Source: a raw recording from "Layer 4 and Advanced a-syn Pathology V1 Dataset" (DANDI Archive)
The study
The authors injected alpha-synuclein preformed fibrils, which seed Lewy-like aggregates, into mouse primary visual cortex (V1) and imaged neuronal calcium there in living mice, in layer 4 at 3-6 months and in another mouse line at a more advanced stage.

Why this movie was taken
It is one of many recordings collected to follow V1 activity after injection; nobody chose it for what it shows. It is a spontaneous activity run in Scnn1a-Cre:GCaMP8s mouse 1459, 3 months after injection; the file does not say whether this mouse got fibrils or was a control. Two-photon imaging of GCaMP8s, mainly in layer 4 excitatory neurons, which brightens when they fire and does not label aggregates. Left: fluorescence, fixed contrast. Right: dF/F of the same field against each pixel's 30th percentile, black 0% to white +106%; fine speckle is noise, embossed edges are tissue motion. Clip 0 to 59.6 s, 150 frames, each averaging 4 raw frames (10 Hz), so brief events are blurred. Frames rigidly aligned and smoothed; bleaching not corrected. Scale not recorded; view may be rotated or mirrored.

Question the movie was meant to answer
Which cells change in brightness during spontaneous activity, when, and how are these changes distributed over the field and in time?

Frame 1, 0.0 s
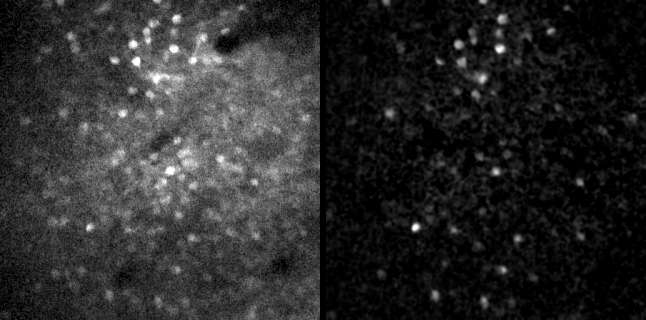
These are mainly layer 4 excitatory neurons of mouse primary visual cortex, the cells that receive much of the visual thalamus's input and pass it to other layers while also exciting one another. When such a neuron spikes, calcium enters through voltage-gated channels and binds GCaMP8s, so its soma brightens within a frame or so and dims as calcium is cleared. The hazy glow between somata is neuropil, the mixed signal of labelled dendrites and axons, and the dark gaps are probably blood vessels that block or exclude fluorescence. With no stimulus driving the cells, the run asks which neurons fire on their own and whether they do so together. Alpha-synuclein aggregates could disturb this, but they are not labelled, and this mouse may be a control.

The network is already active in a sparse, uneven way. A group of somata beside the large vessel sits well above baseline together, while a single strongly active cell and a few weaker ones are scattered far from it, and most of the neuropil stays near baseline. This looks like recent firing in a subset rather than a field-wide event. One frame cannot show whether these cells are rising or decaying, and uncorrected bleaching could slightly inflate the earliest values.

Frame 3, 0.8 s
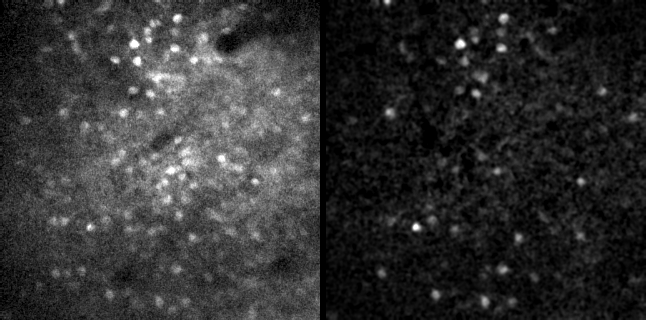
The active group beside the large vessel is not firing as a unit. Over 0.8 s one of its somata climbs steadily to become the brightest in the group, and a smaller neighbour also rises, while two others fade. The rising cells have probably fired again, with calcium entering faster than it is cleared, and the fading ones are probably in the decay after earlier spikes. This answers the question left open by the first frame: the group holds both rising and decaying cells, so shared elevation does not mean synchronous firing.

Elsewhere, an isolated neuron across the field from this group goes from baseline to clearly active, and a mid-field cell dims. The strongly active lone cell stays high, which suggests continued firing, since GCaMP8s would be expected to decay noticeably in this time. The neuropil lifts only slightly, and faint edges near the vessel suggest some tissue motion, so I would not read that lift as a population event.

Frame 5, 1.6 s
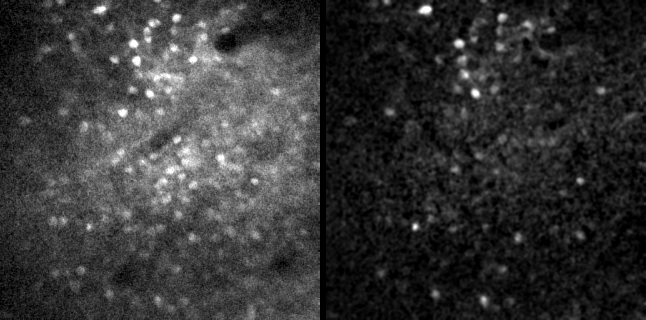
Activity is being handed from one neuron to another inside a weak rise that spans the field. A soma at the field edge, outside the main group by the large vessel, goes from baseline to among the brightest cells between 1.2 and 1.6 s, probably a short burst of spikes. Within the group, one soma climbs over the whole interval and a close neighbour switches on only late, while the earlier leader peaks near 1.2 s and then eases off. Neighbours therefore fire within about a second of each other but with staggered onsets, which could reflect shared input or local excitation; the frames cannot separate these.

Neuropil has risen by about a tenth in most regions since the start, and more somata are raised at 1.6 s than at any earlier moment. That could be weak shared input reaching much of the labelled population, since neuropil pools many neurites, but it is small beside the changes in single somata.

The strongly active lone cell finally dims, probably because its firing slowed and calcium is being cleared, and several scattered cells fade too. Edges around the vessels have strengthened. A small shift in depth could brighten one soma and dim its neighbour, so opposite changes do not rule out motion.

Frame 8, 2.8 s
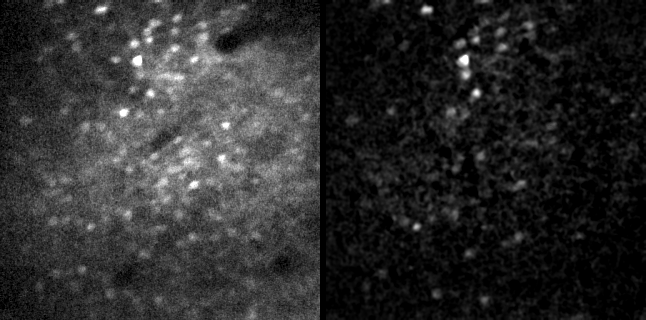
Firing is narrowing onto a few neurons in the group beside the large vessel while much of the field quiets. One soma there climbs from moderate to the brightest cell between 1.6 and 2.4 s and then holds, probably a spike train that keeps calcium entry ahead of clearance. Its upper neighbour fades throughout, and the one just below peaks near 2.0 s and eases off, so the group's onsets remain staggered. The edge soma stays high until about 2.4 s and then drops, so it probably fired for longer than the short burst I suggested. The lone cell and several scattered cells keep decaying.

Two mid-field somata become conspicuous in raw fluorescence, but one barely exceeds its own baseline and the other rises only modestly. Tissue moving in depth could have brought them back into focus, so they are weak evidence of firing. The lower neuropil signal by 2.8 s could likewise reflect less network activity or that motion.

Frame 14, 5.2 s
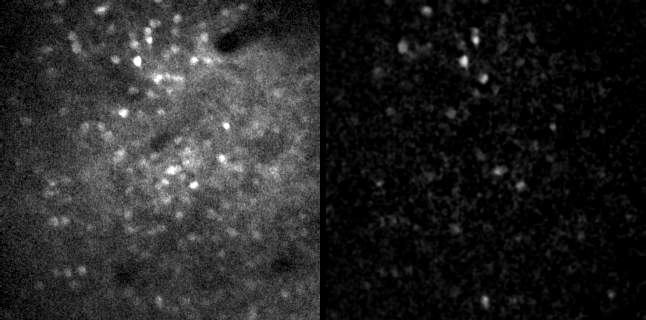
Firing continues in the leading soma beside the large vessel and then wanes, while a tissue shift near 4.0 s interrupts the view of most other cells. The leader stays near its peak until about 3.6 s, then declines over more than a second, slower than I would expect from GCaMP8s after one spike, so it probably keeps firing at a falling rate. A distant soma flares at 3.6 s, and another, farther from the group, flares near 4.0-4.4 s; both are short-lived. One mid-field soma I called weak evidence at 2.8 s rises clearly to 3.6 s and stays up until about 4.4 s, so its firing is more convincing.

Dozens of somata lose signal within 0.4 s at 4.0 s, too many and too abruptly to read as separate neurons falling silent, and the raw somata smear at the same moment. Many more cells then brighten than dim up to about 5.6 s. The likeliest reading is a brief change in imaging depth and a return. The edge soma's second brightening, peaking at 4.0 s, and the rise by 5.2 s of a soma just below the leader may therefore be renewed firing, refocusing or both.

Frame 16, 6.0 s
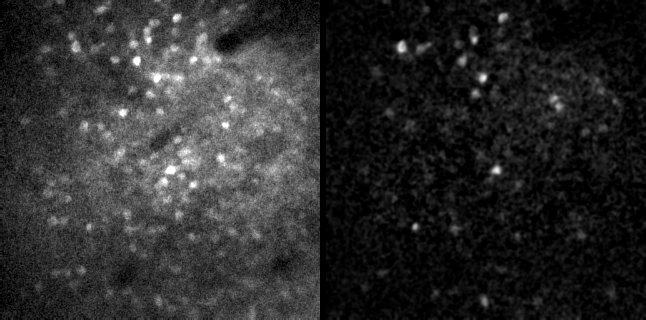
Neurons that were active in the first second become bright again, joined by a few that were not, and together they are still a small minority. In the group beside the large vessel, the leader of recent seconds keeps fading as its calcium is cleared, while the soma just below it becomes brighter than it. A soma in the middle of the field, different from the one that flared at 3.6 s, climbs steadily while that neighbour stays low. By 6.0 s a soma near the vessel and the small isolated cell far from the group are rising too. These four, the isolated cell included, were all clearly raised at 0-1 s, so this is a return of the same neurons. Renewed firing could bring them back, but so could tissue settling to its earlier depth after the shift near 4.0 s.

Better evidence of new firing comes from cells that were weak at the start. On the group's side away from the vessel, one soma climbs throughout, probably through repeated spikes, and an adjacent pair across the field switches on between 5.6 and 6.0 s. Neuropil around the pair lifts too, which could reflect shared local input to that region. A small focus shift could also contribute, so whether this lift persists matters.

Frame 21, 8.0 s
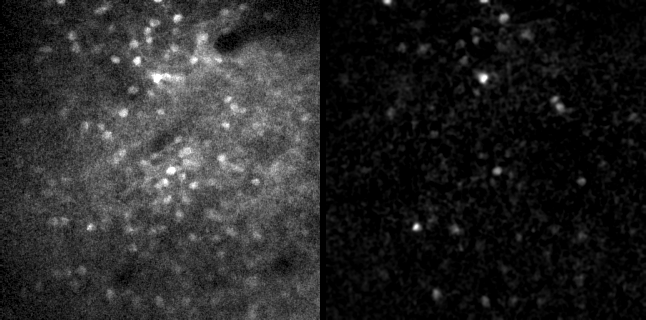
Firing settles into two sustained neurons while several of the cells that brightened around 6.0 s fall away. In the group beside the large vessel, the soma below the former leader stays high and is the group's brightest by 8.0 s, probably through repeated spikes because GCaMP8s would otherwise decay. Its lower neighbour fades, and the soma on the side away from the vessel drops sharply by 6.4 s. The mid-field soma peaks near 6.4 s and then dims as calcium is cleared. Far from the group, the small isolated soma, the lone bright cell of the first seconds, weakens briefly and then climbs from 6.8 s to become one of the brightest again. It is high together with the group's leader, as it was at the start, so the two may share input or depend on the same imaging depth; distance alone does not make them independent.

The adjacent pair stays active, but the neuropil lift around it is gone by about 6.4 s, so shared local input to that region was brief at most. The pair, the mid-field soma and a vessel-side soma look weaker near 7.6 s and partly recover by 8.0 s, which may be a focus shift. Two somata appear at the field border, where motion could also bring them into view.

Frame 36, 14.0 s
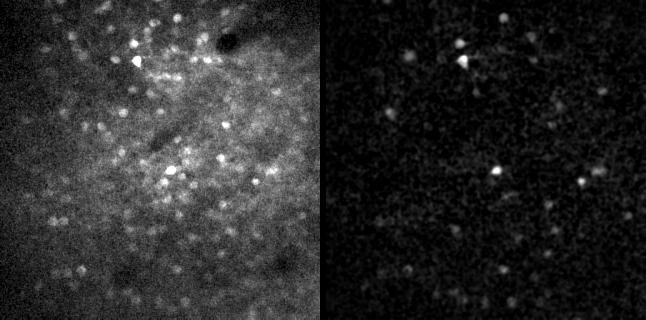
Firing is handed over slowly this time, as the two sustained neurons give way to others over seconds. Neuropil and somata first dim together by about a tenth between 7.6 and 8.8 s and then partly recover, so part of the early fading may be shared rather than each cell's own. The small isolated soma weakens from 8.4 s and is nearly gone by 12.8 s. The group's sustained soma holds until about 9.6 s, falls in steps and is near baseline by 14.0 s; so gradual a fall suggests a declining spike rate rather than calcium clearance alone. The adjacent pair also fades, both cells together, which is compatible with shared input.

Meanwhile, a soma across the field rises by 10.0 s and stays bright for about 4 s, and one near the group at the field border peaks near 11.6 s. The mid-field soma climbs again from about 11.6 s, probably renewed firing. By 14.0 s a group soma that was near baseline at 12.8 s is as bright as the mid-field soma. It is the neuron that led the group at about 2.4-4 s, now firing again after several quiet seconds, and the neighbour above it had begun rising by 12.0 s. Neuropil shows no matching surge, so activity remains sparse.

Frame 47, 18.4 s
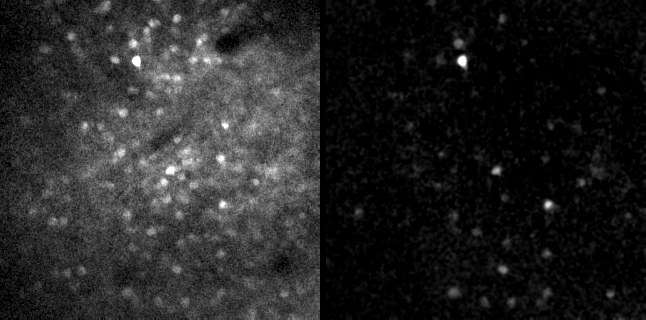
Activity is now dominated by one persistently firing neuron. The group soma that brightened at 14.0 s reaches the top of the display by about 15.6 s and is still there at 18.4 s. A single burst would not explain more than 4 s of high calcium; repeated spiking, which keeps renewing calcium entry, is more likely. Its signal saturates the dF/F display, so changes in its firing rate near the peak are hidden. The neighbour above it fades almost to baseline by about 18.0 s and partly recovers by 18.4 s, so sharing a location still does not impose a shared firing pattern.

The mid-field soma stays bright until about 15.6 s, then drops to a lower but still raised level, probably through slower firing. Another soma farther from the group comes on weakly with the leader at 14.0 s, then jumps by 17.6 s to a peak near 18.0 s and stays bright. Neuropil lifts slightly around 16.0-16.8 s and then subsides, but raw somata blur at the end of that lift, so a focus shift could contribute.

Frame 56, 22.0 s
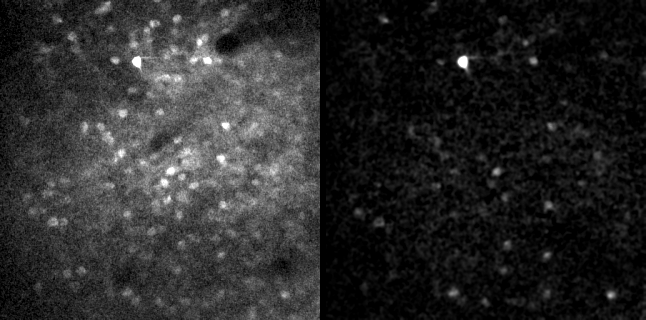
One group neuron keeps its calcium high while activity in the rest of the field stays weak and changes hands. It has now been elevated for about 8 s with no visible decay, so repeated spiking remains likely, although slow calcium clearance in a stressed cell could look similar. A short process below the soma is raised from 19.2 s, probably a proximal dendrite carrying the calcium signal. A thin sideways streak, clearest at 22.0 s, could be another neurite or a scan-line artefact of so bright a cell.

This neuron does not recruit its neighbours: the soma above fades to near baseline by 19.6 s. The distant soma that switched on at 17.6 s falls by 19.6 s and stays weak, and the mid-field soma dims, then recovers slightly by 22.0 s. A few somata between the group and mid-field rise weakly in turn, each for under a second or so. A vessel-side soma switches on by 21.6 s and persists, and one in a far corner gradually strengthens. Neuropil shows no matching surge.

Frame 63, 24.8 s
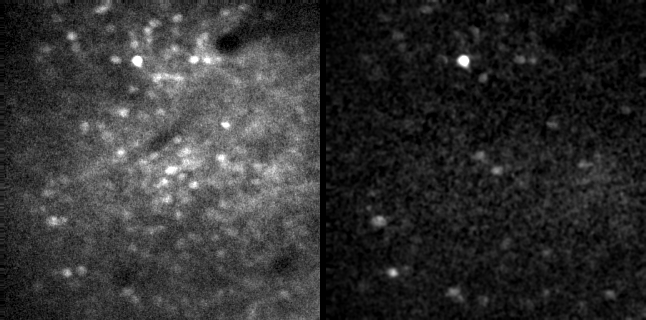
The same group neuron keeps its calcium high, now for almost 11 s, while most other activity dies down and a few cells come on late. Its soma still saturates the dF/F display, but the process below it and the sideways streak become weaker by 24.4 s. Calcium may therefore be starting to fall out of sight above the display limit, or the focus may have shifted.

The vessel-side soma, the far-corner soma and a soma beyond mid-field fade over 1-2 s, more like slowing firing in separate cells than a shared shutdown. Several others rise only briefly.

From 23.2 to 24.8 s neuropil brightens by just under a tenth on average across the whole field, not only below the vessel, and at 24.8 s two distant somata on the opposite side come on and the mid-field soma strengthens. A weak input reaching much of the population could do this; in other V1 recordings, neuropil fluctuations not tied to a stimulus are coherent over long distances (PMC5519560). Most somata do not join in, and raw somata soften at 24.4 s, so refocusing remains an alternative.

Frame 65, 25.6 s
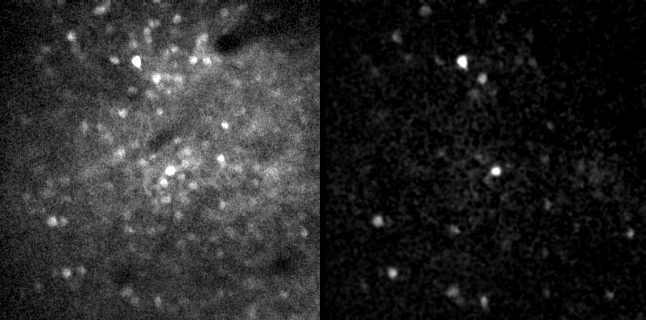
The mid-field soma fires strongly while the group neuron's calcium stays high, so two well-separated cells now dominate. The mid-field soma is only moderately raised through 25.2 s, then jumps to near the top of the dF/F display by 25.6 s, probably a burst of spikes. Its close neighbour instead fades toward baseline. Somata look slightly sharper at 25.6 s, and a small depth change can brighten one soma while dimming the next, so refocusing may exaggerate the jump.

The two distant somata that came on at 24.8 s stay active, which makes real firing more convincing for them. The neuropil lift seen then is shrinking by 25.2 s and gone by 25.6 s, so any shared input was brief. In the group, the soma diagonally below the persistent neuron climbs steadily while a vessel-side pair fades, so neighbours still follow separate courses. A few weak cells near the field borders also appear, but sharper focus could contribute to these.

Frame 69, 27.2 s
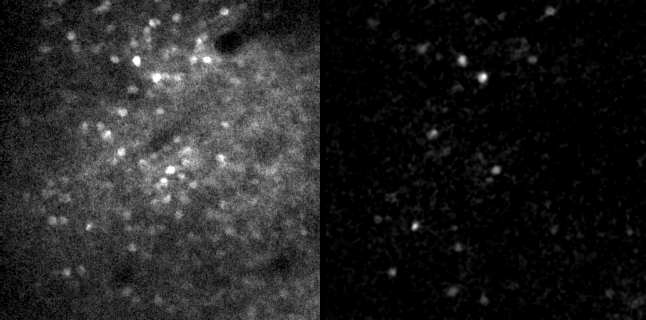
The neuron that has held the group's lead since 14.0 s finally falls, and its neighbour takes over. Its signal leaves the top of the dF/F display after 26.0 s, loses about a third between 26.4 and 26.8 s, and is still clearly raised at 27.2 s. A drop that quick favours sustained firing that has slowed over the slow clearance I raised at 22.0 s, although saturation hides when the decline began. The soma diagonally below it, which led the group at about 6-10 s, climbs from 26.4 s to become the brightest cell, probably through renewed spikes. This handover need not mean that one drives the other.

The mid-field soma stays high until 26.4 s and then dims alongside the former leader. Of the two distant somata, one is nearly gone by 26.8 s, while the other fades more slowly. Meanwhile the small isolated soma, the lone bright cell of the opening seconds, is back by 26.4 s, and another between the group and the field's edge strengthens by 26.8 s. Neuropil shows no surge and slides down from 26.0 s. Raw somata smear at 26.0 s and sharpen afterward, so refocusing may exaggerate both the falls and the onsets.

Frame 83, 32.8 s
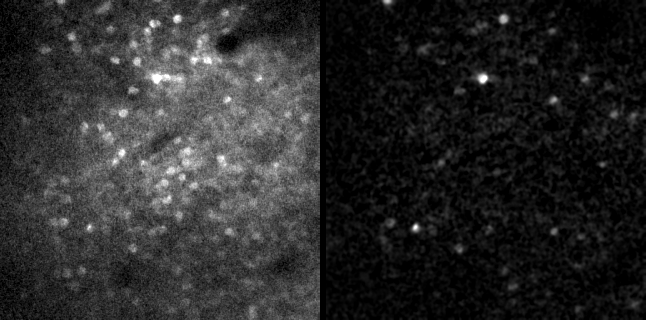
The whole field dims together and recovers, a shared event in an otherwise uncoordinated minute. Neuropil slides down from 27.2 s to a low at 28.8 s, about 10-17% below its 27.2 s level, and has largely recovered by 29.6 s; almost no soma stays clearly raised at the low. The arrangement of somata stays the same, so a change of depth is unlikely. Somata and neuropil lose similar fractions, which fits less light reaching the detector, for example through blood absorption or excitation, at least as well as a pause in network firing; the movie cannot separate these.

On either side of the dip, the neuron that took over the group's lead is bright. It falls to a low at 28.8 s, is high again by 29.6 s and then stays near the top of the dF/F display, so it probably kept spiking apart from any shared pause. The small isolated soma follows a similar course. The former leader is near baseline by 28.8 s and does not return, better evidence that its own firing ended.

The mid-field somata come back only weakly. Across the field, one of the adjacent pair seen at 6.0 s strengthens by 31.6 s and persists, and others appear near the border. Neuropil is slightly raised broadly by 32.8 s.

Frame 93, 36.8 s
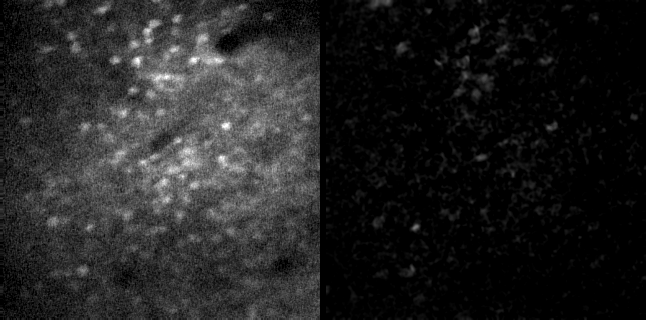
The brain probably moves enough here, perhaps because the mouse itself moves, that the network's activity can be read only in part. The raw somata smear at 33.6-34.0 s and come back in a changed arrangement that again resembles the first seconds of the clip, so a different depth is probably in focus until about 36.8 s. The group leader's compact signal becomes a hooked patch that may mix it with adjacent cells or neurites, then weakens unevenly and is low by 36.8 s. Its calcium may be clearing as firing slows, but loss of focus could produce the same decline.

A neighbour diagonally below the leader strengthens to about 34.4 s and then fades, possibly after a brief burst, and several other group somata come up faintly together, as the same depth would bring them back. The distant small isolated soma weakens at 33.6 s, recovers at 34.0 s, peaks at 35.2 s and then drops by 35.6 s, so it probably fires on through the disturbance before slowing. Neuropil is slightly raised around 33.6-34.8 s and then falls across much of the field. That could be a weak shared input linked to movement followed by a quieter network, but the refocusing prevents me from calling it a population event.

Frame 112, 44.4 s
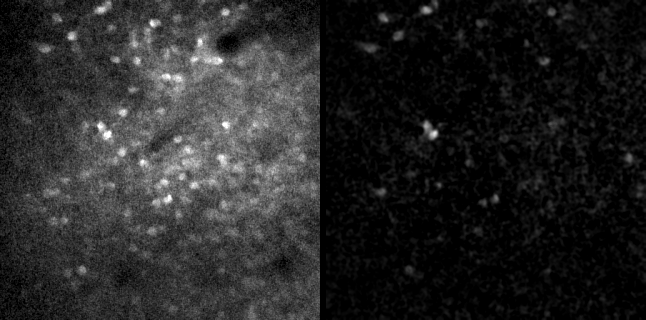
Firing appears in scattered cells outside the group beside the large vessel, which shows little signal. The soma at the field border that burst in the first seconds rises by 38.0 s and peaks near 39.2 s at the top of the dF/F display. It then declines over several seconds, more slowly than GCaMP8s would after one burst, so its firing probably tapers, and it rises again near 43.2 s. An isolated soma far from the vessel flares briefly at 37.2 s and more strongly around 40.8 s, while a lower mid-field soma peaks near 42.0 s and stays raised longer.

Two touching somata brighten together by 38.8-39.2 s, fade, then brighten together more strongly at 44.4 s. Their repeated co-activation suggests shared input or coupling, although optical crosstalk is possible; one stays faintly raised in between while the other is nearer baseline. The tissue smears at 38.0 s, so the first onsets may be exaggerated by refocusing, but the 44.4 s rise occurs in sharp focus.

Sharp somata do not mean the same depth as before. After 38.0 s the arrangement drifts well away from that of the opening seconds, and many cells that were active then lie at the bottom of their range together. The group may be quiet, or part of it may be out of the imaged plane. Neuropil shows no strong surge.

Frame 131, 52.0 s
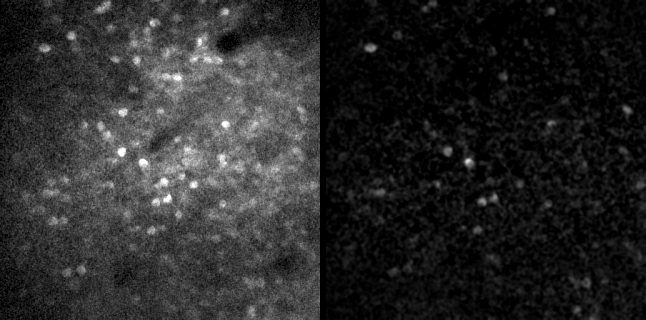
The two touching neurons share an active period, but each follows its own course, and firing then passes to other cells. Both are strongly raised at 45.6 s. By 46.8 s one has dimmed while its partner stays bright; by 47.6 s both are weak, though the partner stays modestly raised until about 51 s. Their changing relative brightness makes optical crosstalk alone less likely and favours separate spike trains, perhaps with shared input.

The lower mid-field soma weakens by 46.8 s and brightens again by 50.8 s, probably renewed firing. A small cluster far from the large vessel stays modestly raised from about 49.6 s, an isolated soma is up from about 48.0 to 49.2 s, and a soma near the field border peaks near 49.2 s. By 52.0 s a faint, intermittent mid-field neuron becomes the brightest cell, probably after a burst that began by 51.6 s.

That cell's neighbour and the field-border soma are stronger at 49.6 and 52.0 s than at 50.8 s. Raw brightness shifts similarly among several somata, so alternating focus may mimic part of this co-activation. Neuropil shows no clear surge, so the activity in view stays sparse.

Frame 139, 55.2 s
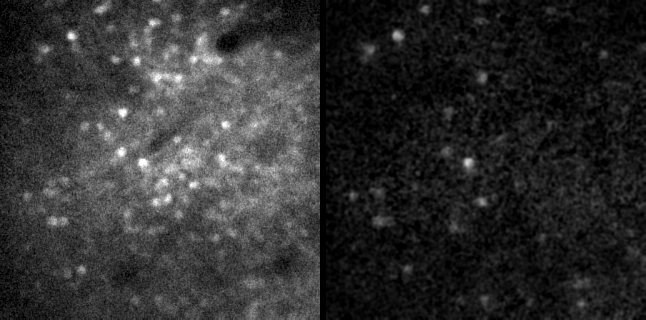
Firing starts up in several separated neurons at different times, while the mid-field neuron that led at 52.0 s probably bursts a second time. Its calcium falls by about half by 53.6 s, then climbs again by 54.8 s and stays high at 55.2 s. The neighbour above it recovers earlier, peaking near 54.0 s, and then fades as the leader rises. Separate firing would explain these opposite courses, but so would a small change of depth.

At the field border, a soma climbs from 53.2 to 54.8 s, probably through repeated spikes, while its close neighbour stays weak until 55.2 s. An isolated soma far from the large vessel and another above the mid-field leader are both on by 53.2 s and persist until 54.8 s, then dim. In the group, the neuron that dominated at 14-26 s shows a brief, moderate rise at 54.4 s, its first clear sign of activity in many seconds.

At 55.2 s several somata that had been at baseline since about 39 s appear together, including the one that led the group at about 30 s, and neuropil is slightly raised. The raw arrangement changes at the same time, so a return of depth is at least as likely as shared firing.

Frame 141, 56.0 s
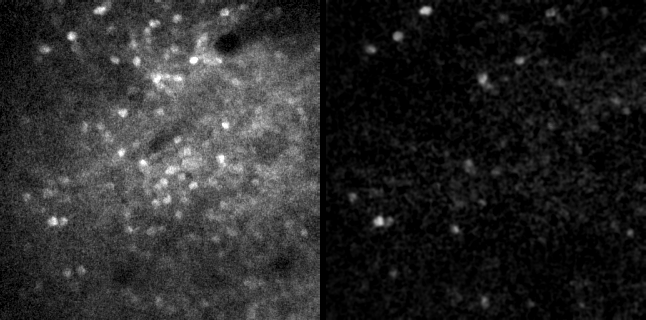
Firing passes from the mid-field leader to several separated neurons, but part of the change may come from depth. The leader dims in steps from 55.2 to 56.0 s and ends only faintly raised, as expected if its second burst is over and calcium is being cleared; a soma below it fades too. Far from the large vessel, one of two touching somata jumps to the top of the active cells by 55.6 s and stays bright while its partner rises much less, so the pair's spike trains probably differ.

At the field border, the soma that climbed until 54.8 s weakens while its close neighbour strengthens, and a third soma nearby switches on only by 56.0 s. Near the large vessel, the soma that led the group at about 30 s stays raised and gains a short diagonal extension, either a dendrite or an adjacent cell, and another comes on late.

Some of the faint somata seen at 55.2 s are gone by 56.0 s, but several that had been at baseline since about 39 s, in the group and far from it, stay up together. That fits tissue settling nearer its earlier depth, although shared renewed firing is possible. Neuropil falls back instead of surging.

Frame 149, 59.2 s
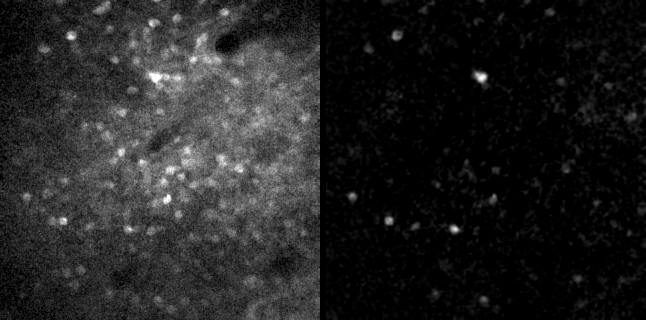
Firing concentrates again in one neuron of the group beside the large vessel. The soma already raised there climbs from 56.0 s, nears the top of the dF/F display by 57.2 s and stays high through 59.2 s, probably through repeated spikes; saturation can hide its exact course. It is the same neuron that led at about 6-10 s and 27-33 s, so one cell has returned to the lead. Its diagonal extension becomes much weaker beside it, and neighbours are not recruited.

The two touching neurons that came on near 55.6 s exchange roles. The brighter one dims until they are much closer in brightness and weak by 57.6-58.0 s, then its partner brightens by 58.8 s while it nears baseline. This reversal strengthens the case for separate spike trains over optical crosstalk, though a focus shift could contribute.

At the field border, one soma falls to baseline by 58.0 s, while another dims and partly recovers. The lower mid-field soma strengthens by 58.8 s as a cell near it switches on. Neuropil declines slightly rather than surging, so the activity in view remains sparse and staggered.

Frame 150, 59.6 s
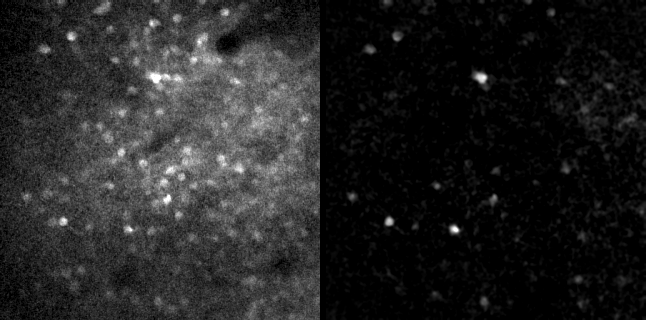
The network ends the clip as it has behaved throughout, with a few neurons holding most of the activity. The group neuron beside the large vessel still has calcium near the top of the dF/F display, now for over 2 s, so it is probably still spiking. Two separated somata far from the vessel stay bright and strengthen further, which suggests continued firing in each. On the other side of the group from the vessel, two nearby somata move in opposite directions, one dimming slightly and the other brightening; their spike trains may differ, though a small depth change could do the same. One small mid-field soma appears only now, and with no later frames its firing cannot be confirmed.

Neuropil below the vessel lifts faintly, but the change is close to the noise and is not a field-wide surge. Over the minute, the spontaneous activity in view was sparse and staggered, apart from a shared dimming near 28.8 s and with repeated depth changes altering which cells could be seen. Without knowing whether this mouse received fibrils, that pattern cannot be linked to pathology.

